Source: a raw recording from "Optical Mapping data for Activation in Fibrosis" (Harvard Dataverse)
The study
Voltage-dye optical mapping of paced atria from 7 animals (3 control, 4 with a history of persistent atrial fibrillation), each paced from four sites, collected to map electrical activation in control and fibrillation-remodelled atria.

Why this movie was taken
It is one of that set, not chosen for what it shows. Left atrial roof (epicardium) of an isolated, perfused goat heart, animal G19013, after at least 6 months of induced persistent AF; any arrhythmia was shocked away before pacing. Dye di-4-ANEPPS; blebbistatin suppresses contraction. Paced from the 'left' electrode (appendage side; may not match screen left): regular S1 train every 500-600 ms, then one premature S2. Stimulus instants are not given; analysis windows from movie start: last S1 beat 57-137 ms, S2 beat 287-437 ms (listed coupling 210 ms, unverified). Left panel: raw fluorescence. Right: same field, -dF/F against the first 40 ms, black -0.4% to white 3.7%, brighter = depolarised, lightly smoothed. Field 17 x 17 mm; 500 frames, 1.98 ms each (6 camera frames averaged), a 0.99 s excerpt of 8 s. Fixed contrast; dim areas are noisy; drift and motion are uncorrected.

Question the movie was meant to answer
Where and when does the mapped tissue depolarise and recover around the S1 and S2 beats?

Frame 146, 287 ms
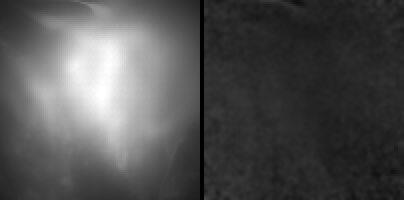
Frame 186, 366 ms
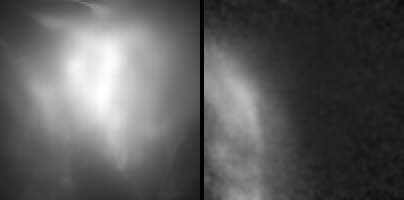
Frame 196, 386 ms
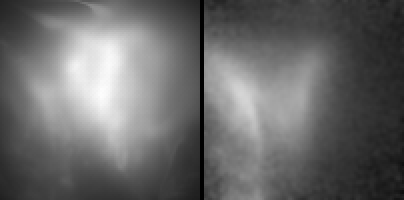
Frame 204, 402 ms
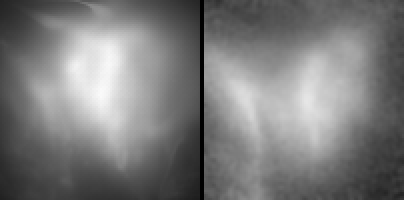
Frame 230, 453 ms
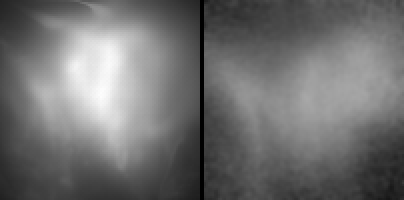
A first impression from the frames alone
Premature wave is held over 20 ms at one thin line, then resumes at ordinary speed. Seen: S2 fills the strip up to the curved edge by about 346-352 ms. At 366 ms the roof beyond is still dark apart from a faint fringe, and by 386 ms it is lit some 4 mm further on. From the earlier timings, the inner border fires at about 348 ms and tissue 1-2 mm away at 371-375 ms (apparent 0.05-0.07 m/s). Speed on either side is about 0.2-0.3 m/s. Established: poor coupling or current-load mismatch can delay a premature wave when sodium current is only partly recovered. Inference: this may be a bundle-to-bundle or layer-to-layer junction that nearly fails at this coupling interval, so a slightly earlier S2 might block there. The step in optical amplitude at the same line exists in every beat and does not itself show delay.

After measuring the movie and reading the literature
Early heartbeat stalls at an atrial boundary
In one fibrillation-remodelled goat atrium, the single premature beat recorded was delayed by 23-32 ms at a curved line before the muscle beyond it fired, but the ordinary beat entered that muscle early by another way, so the delay may be a detour through other layers rather than slow crossing of a nearly failing junction.

What cannot be tested here: other S2 couplings, other pacing sites, the endocardium and histology. One animal and one premature beat carry the finding; its mechanism is inferred.

In this goat atrium with a history of persistent fibrillation, a strip of muscle at screen left fires first and ends at a curved border about 5 mm in. The first reader saw the premature wave held there. The pixels confirm it: in 39 of 39 rows along some 7 mm of the line, tissue 1.5-2 mm beyond fires 23-32 ms after the inner edge, against 0 of 39 rows reaching 10 ms in the regular beat or a later third beat. The roof beyond conducts at about 0.28 m/s.

Optics do not explain it. The early glow beyond the edge is largely scattered strip signal; subtracting it leaves a 28 ms step in S2 and 12 ms in the third beat. At 1.6 mm or more the result hardly depends on the settings, though inside 1 mm it does. Frame averaging and smoothing of about 2 ms are too small, but depth projection mixes layers and could hide the route.

Several measurements go against the first reader's wording. The line is the largest of several steps: 34 of 44 strip rows hold another step of 15 ms or more. The pause is not complete, since signal just outside the line keeps rising throughout 351-371 ms. And the regular beat is no control for crossing: by 89 ms, 2249 of 2352 roof pixels more than 3 mm out are already rising, far beyond predicted scatter (0.49 against 0.04 at the patch), whereas none are in the comparable S2 frame. By half-amplitude, however, the S1 strip still leads that patch by 2 ms, so the early entry is an onset effect.

How S2 enters the roof is unresolved. A faint arc creeping out from the border at 354-364 ms favours slow lateral crossing (about 0.42); delayed entry from another layer remains possible (about 0.33). 'Nearly fails' is untested, and 210 ms is also the table's shortest captured interval, so an earlier stimulus would probably not have captured.

In 0 of 5 other movies is the step as large: controls 2.5→3.5 and 2.9→2.9 ms, other AF animals at most 9.3→15.6 ms, against 7.8→24.5 ms here.

The nearest paper, the matching study PMC8496790, already reports that premature stimulation enlarges slow areas in AF goats only and describes a premature-only line of block. This is a clear new case of that known kind. What remains new is the scatter-checked hold and the apparent difference in how S1 and S2 enter the roof, which endocardial mapping would settle.

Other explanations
1. Deep or remote entry to the roof (about 0.33 for S2). For: in S1, 2249 of 2352 roof pixels more than 3 mm beyond the edge are already above 5 SD at 89 ms, against 0 of 2352 in the S2 frame compared (frame 175; inner-strip signal 0.7-0.95 there, 0.90 in S1). Scatter predicted from the S2 weights gives 0.04 at the S1 patch; observed 0.49. So S1's few-ms step is not a lateral crossing and is not a clean control. Against: by half-amplitude the S1 inner strip (93.4 ms) still leads the patch (95.5 ms), so the early entry shows in onset, not in half-time; and S2 shows no isolated early roof island, its first signal hugging the edge.
2. Light scatter or amplitude step faking the delay (about 0.03). Against: subtraction does not remove it, and the same optics give 12 ms in the third beat.
3. General slowing of a premature wave in remodelled tissue, the line being only its largest step (about 0.15). For: 34 of 44 strip rows also step 15 ms or more. Against: the line's step is larger and present in every row.
4. Longer recovery near the line (contributory, about 0.3, not exclusive). For: 80% optical recovery after S1 about 257-259 ms near the line, 230-238 ms further into the roof. Against: S2 arrives about 50 ms after 90% recovery (291-299 ms) there; tails may carry motion.
5. Motion or drift (about 0.02). Against: a travelling front with a stationary edge.

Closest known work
Nearest, opened and read through: PMC8496790. Same preparation and S1-S2 protocol; premature stimulation enlarges slow regions in AF atria and can create a line of block. Left as new: a scatter-checked per-line hold in one heart, and roof entry that differs between S1 and S2.
PMC7074567 (opened, passages): human right atrium; premature beats increase delay, block and endo-epicardial asynchrony (up to 130 ms). Same idea as rival 1; electrodes, spontaneous extrasystoles, other chamber. It found no correlation of asynchrony with prematurity.
PMC4400155 (opened, passages): depth and lateral-scatter parts of optical upstrokes; rabbit ventricle, method only.
PMC7047215 and PMC11584087 (abstract openings only): models of layer dissociation and breakthrough.
PMC11993803 (abstract opening only): fat between left atrial roof bundles in patients.
Spach 1981/1982 seen only as references.

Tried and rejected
- Scatter as the whole cause: rejected at 1.6 mm and beyond; unresolved within 1 mm.
- S1 as a clean crossing control: rejected, though half-amplitude times alone would not show it.
- 'Only one hold' and 'complete pause': rejected.
- Repeated frames or saturation: excluded.
- Processing: 2 ms frames (6 camera frames averaged) and 1.4 ms / 1 pixel Gaussian smoothing cannot make a 23-32 ms step, and the third beat and S1 went through the same processing. The 0.99 s excerpt holds one S2, so repeatability cannot be judged. The optical depth projection mixes layers and can hide the route.
- Distances in checks were half scale, corrected later. A check failed on a version error.
- Earliest subtracted pixels (row 33, x 6, 356 ms) belong to the strip's upward extension.
- Starreveld PMC7496276 could not be opened.

